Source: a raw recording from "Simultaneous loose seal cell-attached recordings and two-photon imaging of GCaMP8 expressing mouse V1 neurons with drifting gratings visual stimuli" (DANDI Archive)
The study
The authors compare green calcium sensors (jGCaMP8s/m/f, jGCaMP7f, XCaMP-Gf), delivered by AAV to V1 neurons, by imaging layer 2/3 somata and neuropil while recording spikes from one neuron with a pipette.

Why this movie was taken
It is one of many such recordings, not chosen for its content, and may be uneventful. The sensor is XCaMP-Gf (brighter when calcium rises); lightly anaesthetised male mouse, logged depth 89 µm. Top panel: fluorescence, fixed contrast. Bottom: dF/F of the same field against each pixel's 25th percentile in the clip, smoothed, black -12% to white +142%. The recorded pyramidal neuron is about 77% from the left and 58% from the top of each panel. Pixels 0.42 µm. The clip runs 0 to 59.53 s in 243 frames, each averaging 30 raw frames (about 0.25 s), so faster events are blurred. Motion-corrected by the authors; no bleaching correction. Full-field gratings (1 Hz) last 2 s, starting at 1.7 s and every 4 s after: 0, 45, 270, 135, 180, 90, 0, 180, 225, 270, 315, 225, 90, 45, 225°; the last outlasts the clip.

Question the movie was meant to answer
Does fluorescence in the recorded neuron, other cells or neuropil change, when, and how does it relate to the gratings and recorded spikes?

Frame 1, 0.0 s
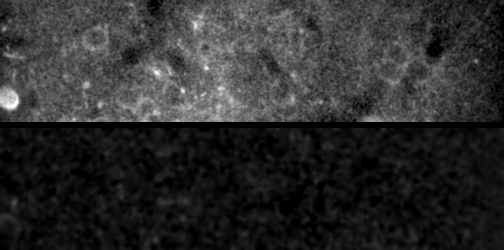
Layer 2/3 of mouse V1 is at rest here, before the first grating at 1.7 s. Dim cell bodies sit in a mesh of axons and dendrites, the neuropil, which supplies most of the diffuse glow. Several somata, including the recorded pyramidal neuron, appear as faint rings because XCaMP-Gf fills the cytoplasm but is largely kept out of the nucleus. The round cell at the left edge is bright throughout, so sensor has probably entered its nucleus, which in other studies often marks overexpression or poor health. Dark gaps and streaks are probably blood vessels or unlabelled cells, and the small bright spots are probably processes.

When a neuron spikes, voltage-gated channels admit calcium; the sensor binds it and brightens, then dims as calcium is pumped out and buffered. V1 neurons are typically tuned to orientation or direction, so each grating should drive only some cells, while neuropil pools many inputs. The pipette reports the recorded cell's spikes, allowing its fluorescence to be compared with its firing.

For now dF/F is near baseline across somata and neuropil, with only a weak rim at the bright left cell. No cell shows a clear calcium rise, although isolated spikes could go undetected.

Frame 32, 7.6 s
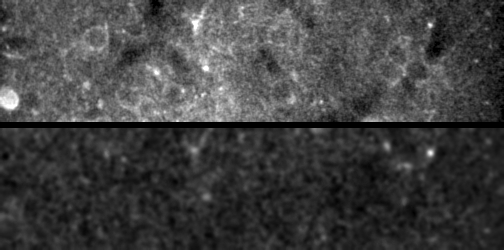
Two gratings (0°, then 45°) have driven little somatic activity, and the main event is a burst in the recorded pyramidal neuron that starts just before the second one. The pipette detects about four spikes at 5.6 to 5.7 s; the soma starts to brighten at 5.7 s, reaches about 50% above baseline at 5.9 s, brightest at its tapered pole, and is nearly back by 6.4 s. The 45° grating begins only at 5.7 s, so it probably did not start this firing. Two spikes at 4.5 s precede a smaller rise, about 20%, at 4.7 s, also in a blank. During the 0° grating no spikes are detected and the soma stays quiet.

A ring-shaped cell at the lower left brightens around its cytoplasm at 6.4 s, 0.7 s after the 45° onset, and is back near baseline by 6.9 s. A brief spike burst would explain this, but one presentation cannot establish tuning.

At 7.4 s a branched process running down from the upper edge lights along much of its length, then dims by 7.6 s. Neighbouring somatic rings keep their contrast, so calcium entry into a dendrite is likelier than a focal shift.

The neuropil rises by a few percent during 0°, then stays low through most of 45° and rises to about 12% only near its end. Weak pooled input fits.

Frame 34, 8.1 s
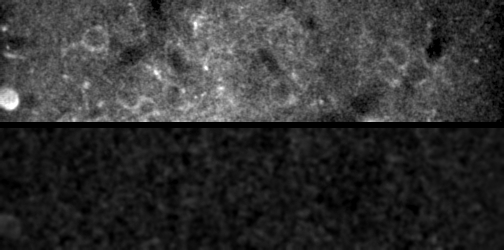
The dendrite that lit near the upper edge clears its calcium, and no soma shows a clear response as the 45° grating ends at 7.7 s. The branched process keeps only part of its signal at 7.6 s and fades further by 7.9 s. The spot beside the dark gap stays bright until 7.9 s and is gone at 8.1 s, so the two do not switch off together. Separate calcium events in a dendrite and perhaps a bouton would explain that. Neighbouring somata keep the contrast between cytoplasm and nucleus, which gives no support to a move out of the plane, although a small axial shift cannot be excluded.

The neuropil is still raised by about 10% at 7.9 s and falls to baseline at 8.1 s, 0.4 s after grating offset. Loss of pooled visual drive, followed by calcium clearance in axons and dendrites, fits this timing. The dark gap looks larger as the surrounding neuropil dims, so its change in outline need not mean movement.

The pipette detects one spike in the recorded pyramidal neuron at 7.9 s, yet its soma shows no clear rise above the neuropil. A single action potential is therefore easily missed in these averaged frames.

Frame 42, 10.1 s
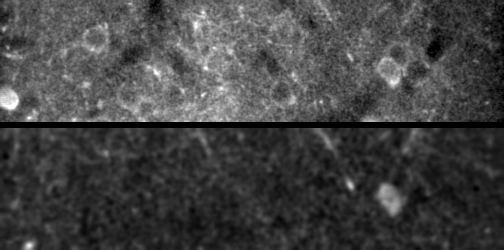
The recorded pyramidal neuron fires a series of bursts, beginning in the blank between gratings. The pipette detects about six spikes at 8.3 to 8.6 s and six more near 9.0 s, and the soma follows in two steps: about 70% above baseline at 8.6 s, down to 36% at 8.9 s, then a peak near 110% at 9.1 s. It drops to about 40% by 9.6 s, so calcium clears in a few tenths of a second. Three spikes at 9.8 s then lift it to about 63%, and it is still near 60% at 10.1 s. The 270° grating, starting at 9.7 s, cannot have caused the main bursts; spontaneous firing or a delayed offset response is possible. It could have contributed to the spikes at 9.8 s, although they come very soon after onset.

At the peak, the cytoplasm outshines the nucleus, where sensor is sparse. A thin process below the soma and faint processes beyond the dark gap light with it, perhaps parts of this cell's dendritic tree.

Neighbouring somata and neuropil stay near baseline through the peak, so the event is local. The branched upper dendrite lights again at 9.6 s, before the grating. By 10.1 s, 0.4 s into 270°, the neuropil has risen to about 13%, as expected for pooled visual input, and scattered processes brighten too.

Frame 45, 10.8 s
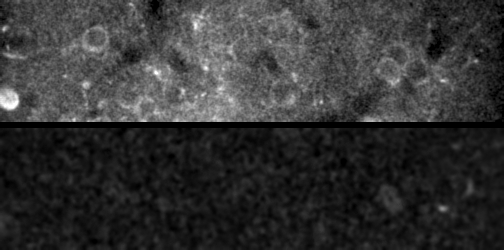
The recorded pyramidal neuron is clearing the calcium from its bursts. Its soma dims at every step from 10.1 s, leaving only a faint cytoplasmic ring above baseline at 10.8 s, about 1.7 s after the peak and 1 s after its last three spikes. Pumping and buffering of calcium, plus its unbinding from the sensor, would give such a tail. The pipette detects no further spikes in this interval, so the 270° grating, now on for 1.1 s (about one drift cycle), is not driving the cell.

The neuropil falls from about 13% at 10.1 s to near baseline at 10.8 s with the grating still on. An early response that adapts, or drive tied to the drift cycle, could give this shape, but one presentation cannot separate them.

The processes lit at 10.1 s are mostly gone by 10.3 s, when a different neurite appears near the right edge for one frame. Neighbouring somata keep their cytoplasmic rings through these changes, so brief calcium entry into separate neurites is at least as likely as processes crossing the plane. The new spots right of the recorded cell at 10.8 s remain ambiguous. No other soma responds.

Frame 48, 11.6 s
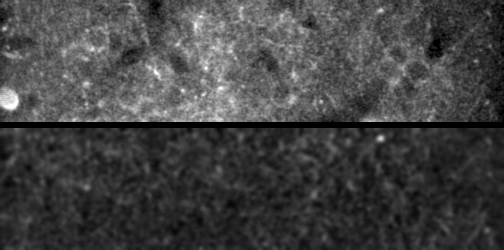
The neuropil brightens again late in the 270° grating, while the recorded pyramidal neuron finishes clearing its calcium. The neuropil climbs from about 2% at 10.8 s to 11% at 11.3 s and 14% at 11.6 s, across the whole field. Pooled calcium entry into axons and dendrites would do this, and a second rise about 1.5 s after the first could reflect the drifting bars, though one grating cannot show it. Its fine, thread-like texture is what many small active processes would give. Neighbouring somata keep their ring contrast, so a move to another depth is not needed to explain it.

The recorded cell is barely above its surroundings at 11.1 s, and from 11.3 s its signal matches the neuropil. The pipette detects no spikes, so the grating does not re-excite it.

The ambiguous spots right of the recorded cell fade by 11.3 s. A compact spot near the upper edge appears at 11.3 s and persists; it could be an active bouton or a neurite drifting into focus. No soma shows a clear response.

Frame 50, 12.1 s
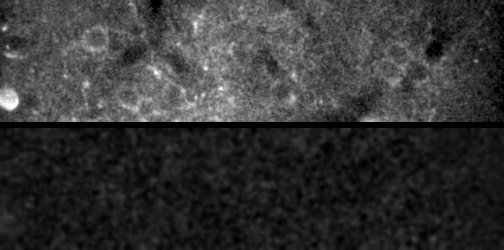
The neuropil falls back as the 270° grating ends at 11.7 s. It is about 10% above baseline at 11.8 s and about 2% by 12.1 s, across the whole field. Loss of pooled visual drive fits this timing, as it did after the 45° grating. Neighbouring somata show no recovery of sharpness to match, so a return in depth is not the better explanation.

The recorded pyramidal neuron has cleared the calcium from its bursts. By 12.1 s, about 3 s after the peak, its cytoplasmic ring is visible in raw fluorescence but no longer stands clearly above baseline in dF/F. No somatic response to the grating appeared, and the pipette detected no spikes from the last burst at 9.8 s until a single one near 12.1 s, after offset.

The compact spot near the upper edge fades, and at 11.8 s a short neurite segment left of the recorded cell appears for that frame alone. The same segment lit at 10.1 s, so it is probably a real process with brief calcium entry, although a small shift in depth remains possible.

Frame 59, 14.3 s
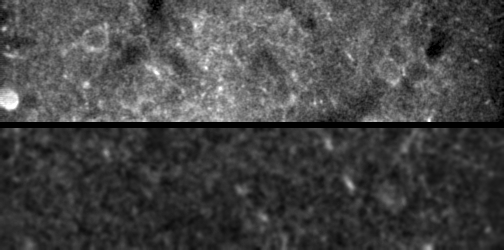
The recorded pyramidal neuron fires another burst, starting just before the 135° grating. The pipette detects about five spikes from 13.6 to 13.8 s; the soma begins to brighten at 13.5 s and peaks at 13.8 s near 60% above baseline, about half the 9.1 s peak, brightest at its tapered lower pole. Firing starts before the 13.7 s onset, so the grating probably did not trigger it, although an early visual response could have added to the peak. A single spike at 12.1 s is followed by only a faint rise at 12.3 s.

The ring-shaped lower-left cell, probably the one that brightened during 45°, rises at 13.5 and 13.8 s, to about 37%. Two cells starting together suggests shared spontaneous input, perhaps an anaesthesia-related up state, but one coincidence is weak evidence.

By 14.3 s the recorded soma has halved to about 30%, and the lower-left cell has faded into the neuropil, which is itself rising: about 7% at 13.8 s and 15% at 14.3 s, 0.6 s into the grating. That timing suits pooled visual input to axons and dendrites. Several neurite segments light with it, while neighbouring somatic rings keep their contrast.

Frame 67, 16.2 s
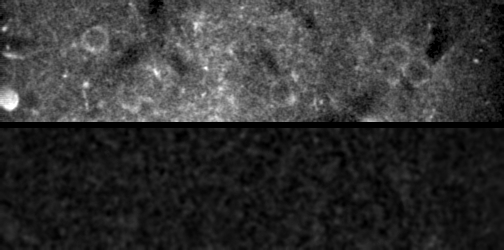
The neuropil stays raised through most of the 135° grating and drops only after it ends. It is 10 to 15% above baseline for most of the time from 14.3 to 16.0 s, dipping to 6% at 14.8 s, then falls to about 1% at 16.2 s, 0.5 s after offset. Pooled visual input that is switched off with the grating explains this well. Neighbouring somata keep their rings, and the dark gap looks longer at 16.2 s mainly because the tissue around it has dimmed.

Two somata brighten weakly at 15.7 s, as the grating ends: the ring-shaped lower-left cell, rising to about 35%, and the soma just above the recorded cell, to about 30% around its cytoplasm. Both are fading by 16.0 s. A late response to the grating or shared spontaneous input could cause this.

The recorded pyramidal neuron has no detected spikes here, and its soma sinks from about 30% at 14.3 s to the level of the neuropil by about 15 s. The faint wedge near its margin at 16.0 s lies between it and the soma above, so it is not a new burst. The spot at the upper left lights repeatedly in the same place (14.8, 15.0 and 15.7 s), which suits an active bouton.

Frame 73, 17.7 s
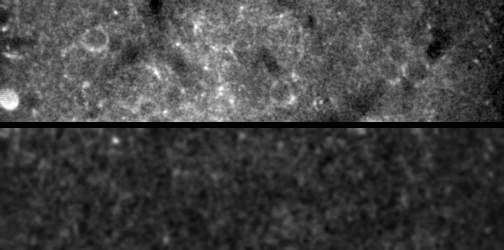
Between gratings, the recorded pyramidal neuron has no detected spikes and stays at baseline up to the 180° onset at 17.7 s. Its earlier bursts are therefore not a regular feature of the blank periods.

At 16.7 s, a neurite running from the upper edge toward the somata around the recorded cell brightens, with a strong spot below that cell and a faint process at the right edge. All are gone by 17.0 s. Brief calcium entry into one or more neurites would explain this. Several separate processes appear together, so a momentary focal shift is possible, but the neighbouring rings and the dark gap do not change to match.

The compact spot at the upper left lights at 17.2 s, weakens at 17.5 s and brightens again at 17.7 s, in the same place as before, so it is probably an active bouton.

The neuropil rises to about 9% at 17.5 s, before the grating, and 13% at 17.7 s. The part before onset cannot be evoked by 180°; spontaneous input is likelier. A soma left of the recorded cell brightens faintly with it, to about 20 to 25%, perhaps sharing that input.

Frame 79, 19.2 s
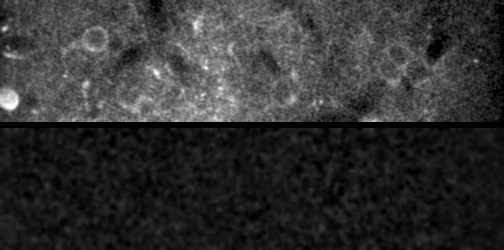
The 180° grating, on for 1.5 s (about one and a half drift cycles), drives no visible somatic calcium rise. The recorded pyramidal neuron stays near baseline and the pipette detects no spikes in it.

The neuropil does the opposite of a simple visual response. The glow that began before onset falls from about 13% at 17.7 s to 7% at 18.0 s and 4% by 18.5 s, and apart from a faint, brief rise at 18.9 s it stays low, reaching about 1% at 19.2 s. The end of spontaneous input probably dominates, and could hide a weak response to this direction; visual suppression is also possible. The soma left of the recorded cell that had brightened with the pre-stimulus glow also fades by 18.0 s, as shared spontaneous input would predict.

The compact upper-left spot dims by 18.0 s and is gone by 18.2 s, with only a faint trace at 18.4 s. Calcium clearance in a bouton fits, and its timing gives no support for visual drive.

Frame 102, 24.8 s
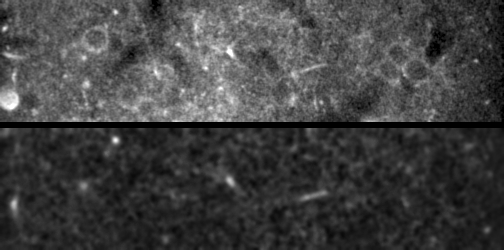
The neuropil responds to the 90° grating. It sits at baseline until the 21.7 s onset, rises to about 9% at 22.1 s and 12% at 22.4 s, stays near 6% to offset at 23.7 s, and is back to zero by 24.4 s. Somatic rings stay clear throughout, so pooled visual input to axons and dendrites is the best explanation. In other work on mouse V1, neuropil responds to moving gratings more reliably than nearby cell bodies (PMC5519560). The glow returns at 24.6 to 24.8 s with no grating on, so spontaneous input adds to it.

A neighbour of the recorded pyramidal neuron, on the side facing the dark gap, shows a weak calcium rise around its cytoplasm at 21.2 s, before the grating. It is not raised at 22.1 s, so it probably fired a few spontaneous spikes. The recorded cell has no detected spikes and no transient, including during 90°.

During the grating, at 22.9 s, a compact spot at the lower left and part of a neurite beside the upper-left soma brighten together, perhaps driven by it. At 24.8 s other spots and segments light, including one just above the bright left cell and a straight one left of the recorded cell. Calcium entry into separate neurites or boutons would explain these, although processes crossing the plane remain possible.

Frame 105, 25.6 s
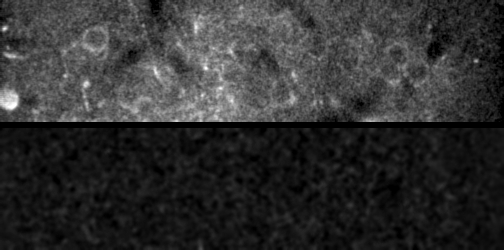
Late in the blank before the 0° grating at 25.7 s, the tissue returns to its quiet baseline. No soma shows a calcium rise, and the pipette has detected no spikes in the recorded pyramidal neuron since 13.8 s.

The neuropil is still about 13% above baseline at 25.1 s, then falls to 3% at 25.3 s and baseline at 25.6 s. This glow began and ended well after the 90° grating had stopped at 23.7 s, so it was not visually driven; a brief spell of shared spontaneous input, as lightly anaesthetised cortex often shows, would fit.

The lit processes fade in stages. The upper-edge spot and the segment above the bright left cell are nearly gone by 25.1 s, while the compact central spot and the straight neurite persist. Both collapse by 25.3 s, leaving only a faint trace of the central one. Rapid calcium clearance can account for this, since the recorded soma has lost half its signal in a similar time. Somatic rings hold their contrast as the neurites fade, so leaving the plane is possible but not needed.

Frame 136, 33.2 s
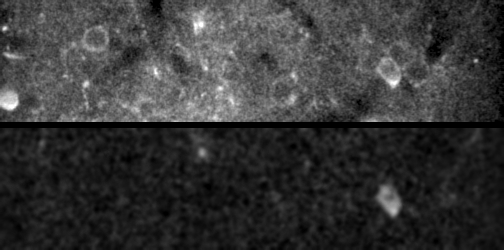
The recorded pyramidal neuron fires its strongest train during the 0° grating. The pipette detects about 12 spikes at 25.8 to 26.1 s, starting 0.1 s after the 25.7 s onset, and 21 more at 26.5 to 27.2 s; the soma is above 100% by 26.1 s and its brightest parts exceed the top of the scale (142%) until about 27.6 s. Its neurites light too: one runs sideways away from the dark gap, another leaves the tapered lower pole. A branched process beyond the gap lights in step, as it did faintly at 9.1 s, so it may belong to this cell. Spikes invading the dendrites would explain this. Visual drive fits the timing, but the first 0° grating evoked no spikes, and the pipette's mean command voltage is positive around this period, so the electrode may have driven the cell.

Six more spikes at 28.4 to 28.8 s, after offset, lift the falling signal again, to about 94%. It then clears slowly, reaching baseline only at about 31.5 s, during 180°.

The upper-left ring-shaped soma bursts at 28.3 s, in the blank: its cytoplasm rises by about 70%, with a long neurite running toward the left edge, and fades by 28.8 s. It is probably spontaneous.

Neuropil stays low through 0°, then reaches about 9% during 180°. The recorded cell fires again near 32.9 s (about five spikes), rising to 73% at 33.0 s and 51% at 33.2 s, before the 33.7 s grating.

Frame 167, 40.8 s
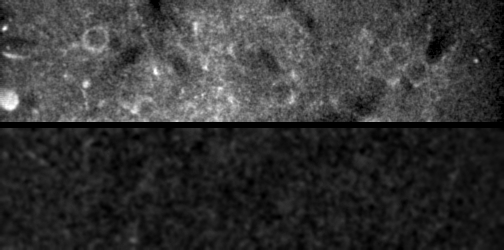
The recorded pyramidal neuron finishes its pre-stimulus firing and is not driven by 225° or 270°. Three more spikes (33.3 s, and two at 33.6 s) lift the soma from 40% back to 55% at 33.7 s, just as the 225° grating begins. It falls to about 13% at 34.4 s and to baseline by 35.7 s, with no spikes detected during that grating. One spike at 37.7 s, at the 270° onset, and two at 40.3 s in the next blank leave only faint rises, the second about 15% at 40.6 s.

The neuropil scarcely changes with 225°, staying at or below about 5%. With 270° it responds clearly: 6% at 37.9 s, 13% at 38.1 and 38.4 s, then 7 to 11% until it drops to 2% at 39.6 s, at grating offset. The first 270° grating also raised it within 0.4 s and again late in the presentation, so this response repeats. Pooled visual input to axons and dendrites fits; somatic rings stay crisp at its peak.

A short process left of centre brightens at 38.4 s, and compact spots flash elsewhere at 37.4, 39.1 and 40.6 s, probably boutons or neurites. No other soma responds clearly, and the tissue is quiet at 40.8 s.

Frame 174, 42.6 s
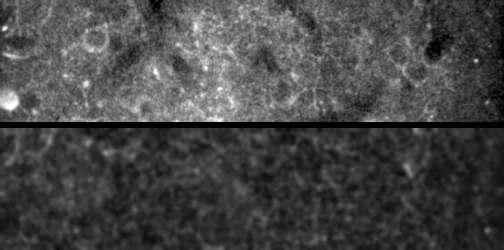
A previously inconspicuous neuron left of centre fires what is probably a spontaneous burst. Its soma is at baseline at 40.8 s and strongly raised, by about 55 to 65%, at 41.1 and 41.3 s, 1.4 s after the 270° grating ended and before 315° begins at 41.7 s. Calcium also rises in a neurite running sideways toward the recorded cell, as expected if spikes invade it. The soma halves by 41.6 s, then brightens again to about 43% at 41.8 s with the same neurite, so it probably fires a second, smaller burst. That comes so soon after the 315° onset that visual drive is doubtful. By 42.1 s only a faint soma remains and by 42.3 s it is nearly lost.

The recorded pyramidal neuron stays near baseline with no detected spikes, so the two cells do not burst together here. A compact spot beside the upper-left soma flashes at 41.3 s and again, more brightly, at 42.1 s against quiet neuropil, which favours an active bouton.

The neuropil rises briefly at 41.3 s in the blank, then from about 1% at 42.1 s to 16% at 42.6 s, 0.9 s into 315°. Somatic rings stay crisp, so pooled visual input is likely for the second rise.

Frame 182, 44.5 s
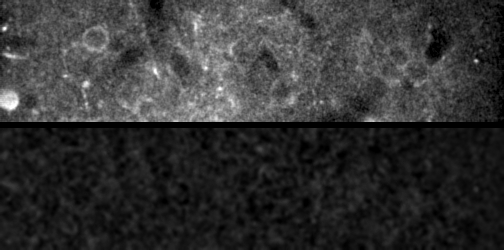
The neuropil stays raised, unevenly, through the 315° grating and settles after it ends at 43.7 s. It is near 15% at 42.6 to 42.8 s, 6 to 8% at 43.0 to 43.3 s, 13% at 43.5 s, still 6 to 10% until 44.3 s and about 2% at 44.5 s. Somatic rings keep their contrast through these swings, so pooled input to axons and dendrites is a better account than movement in depth, though the lag after offset suggests some spontaneous activity as well.

A small soma just beside the upper-left ring-shaped cell brightens at 43.3 s, to nearly 40%, late in the grating, and is fading by 43.5 s. It may be visually driven, but one presentation cannot establish tuning. The recorded pyramidal neuron stays near baseline with no detected spikes, and the neuron that burst at 41.1 s shows no clear renewed rise.

A straight neurite near the lower edge, faint at 42.8 s, brightens strongly at 43.5 s, then vanishes. At 44.3 s, a long oblique process links a spot to a diffuse patch left of centre, perhaps a dendrite near an out-of-plane soma, and is essentially gone by 44.5 s. Local calcium entry or a process crossing the plane could explain either.

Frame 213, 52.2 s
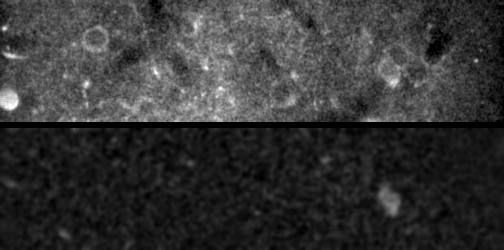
The recorded pyramidal neuron fires during the second 90° grating, building up in steps. The pipette detects about four spikes at 49.9 to 50.3 s, four at 50.6 to 50.9 s and seven at 51.4 to 51.8 s; the soma climbs from baseline at 49.7 s to about 30% at 50.4 s, 45% at 50.9 s and a peak of 77% at 51.9 s, then halves by 52.2 s. Firing starts 0.2 s after onset and stops as the grating ends at 51.7 s, so visual drive is plausible. However, the first 90° grating evoked no spikes, and the pipette's mean command voltage is positive around this time.

The neuropil rises with both gratings, to about 12% during 225° and 13% during 90°, and sinks in the blanks, as pooled visual input would predict.

The small soma beside the upper-left ring-shaped cell lights brightly at 47.5 s, to nearly 60%, and is fading at 47.7 s as 225° ends. It may be a late visual response or spontaneous.

A forked neurite beside the upper-left soma and a compact spot at the lower left brighten during 90°, most at 50.9 s, and are gone by 52.2 s. The same two places lit during the first 90° grating, at 22.9 s, which makes them the best candidates here for a repeated, direction-related response.

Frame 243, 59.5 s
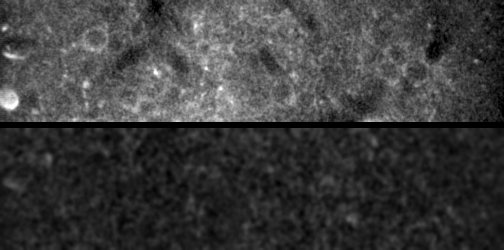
The recorded pyramidal neuron clears its latest calcium rise and is not driven by 45° or 225°. Its soma falls from about 36% at 52.2 s to baseline by 53.4 s, before 45° begins at 53.7 s, and stays there; the pipette detects no spikes after 51.8 s.

A soma beside the bright left cell, previously inconspicuous, shows two ring-shaped calcium rises: about 43% at 55.1 s, 1.4 s into 45°, and about 29% at 58.8 s, 1.1 s into 225°. Each fades within about half a second. Both fall in gratings, so visual drive is possible, but earlier 45° and 225° presentations produced no comparable rise in it. The lower-left cell that brightened during the first 45° grating does not respond, so its tuning remains unsupported.

The neuropil is near baseline in the blanks at 53.4 and 57.1 s, rises to about 9 to 10% during 45° and 8 to 9% during 225°, and declines over about 1 s after 45° ends. Pooled visual input fits, and somatic rings do not lose contrast.

A patch at the upper-left edge lights at 54.6 s and, more strongly, at 56.1 s in the blank, probably calcium entry into a process or cell at the edge of the field.

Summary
In layer 2/3, spikes admit calcium that brightens XCaMP-Gf. The signal then fades as calcium is cleared and unbinds from the sensor. Here somatic activity is sparse, in single cells, while the neuropil responds weakly but regularly to the gratings.

The recorded pyramidal neuron shows six clear episodes: 5.9 s, just as 45° begins; 8.4 to 10 s, peaking at 9.1 s, mostly in a blank; 13.8 s, starting just before 135°; 26.1 to 28.8 s, the strongest, from 0° into the next blank, with lit neurites; 33.0 to 33.7 s, before 225°; and 50 to 52 s, during 90°. After short bursts the signal halves in about 0.25 to 0.5 s; after the long train it takes over 2 s to clear.

Other somata respond rarely: a lower-left cell at 6.4, 13.8 and 15.7 s, a neighbour of the recorded cell weakly at 21.2 s, the upper-left cell at 28.3 s, a neuron left of centre at 41.1 s, a small soma at 43.3 and 47.5 s, and one beside the bright left cell at 55.1 and 58.8 s. Neuropil rises by about 4% of baseline on average with a grating, and also brightens at times in blanks.

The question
Largely answered. Fluorescence in the recorded neuron follows its detected spikes: every burst of about four or more has a somatic rise within a few tenths of a second, while one or two spikes give a faint rise or none. Neither is consistently tied to the gratings. Firing near 5.6, 8.3 to 9.0, 13.6, 28.4 and 33 s starts in blanks. The trains during 0° (from 25.8 s) and 90° (from 49.9 s) begin 0.1 to 0.2 s after onset, which fits visual drive, yet the first 0° and 90° gratings evoked no spikes. The pipette's mean command voltage was positive around both trains. Of the 97 or so detected spikes, 79 fall in the 3 s periods with a positive mean, so the electrode may have contributed.

Neuropil does relate to the gratings: it is higher during the grating than just before it in 13 of 15 presentations, rises within about 0.5 s and falls within about 0.5 to 1 s of offset. Somatic rings keep their contrast as it rises, so movement in depth does not explain it. Other somata show no established tuning.

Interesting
1. The neuropil responds to most gratings while somata rarely do. Pooled input to many axons and dendrites could explain this, and in other work light anaesthesia strengthens visual responses in neuropil more than in cell bodies (PMC5519560). A small stimulus-locked movement could add to it. I am fairly sure of the locking. Imaging a static structural label in the same plane would separate the two.

2. The recorded neuron often bursts between gratings. Up states under light anaesthesia, intrinsic bursting or current from the pipette could explain this. I am sure of the timing, not the cause. Blank-screen recordings with the pipette held at zero command, and local field potential, would separate these.

3. Neurites act both with and without visible somata. Processes light with the recorded soma (9.1 and 26.1 to 27.3 s) and with others (28.3, 41.1 s), as invading spikes would predict. A forked neurite and a lower-left spot instead light during both 90° gratings (22.9 and 50.9 s), perhaps a tuned dendrite and bouton. Confidence is moderate for the first and low for the second, with two presentations. More repeats and volumetric imaging would test both.

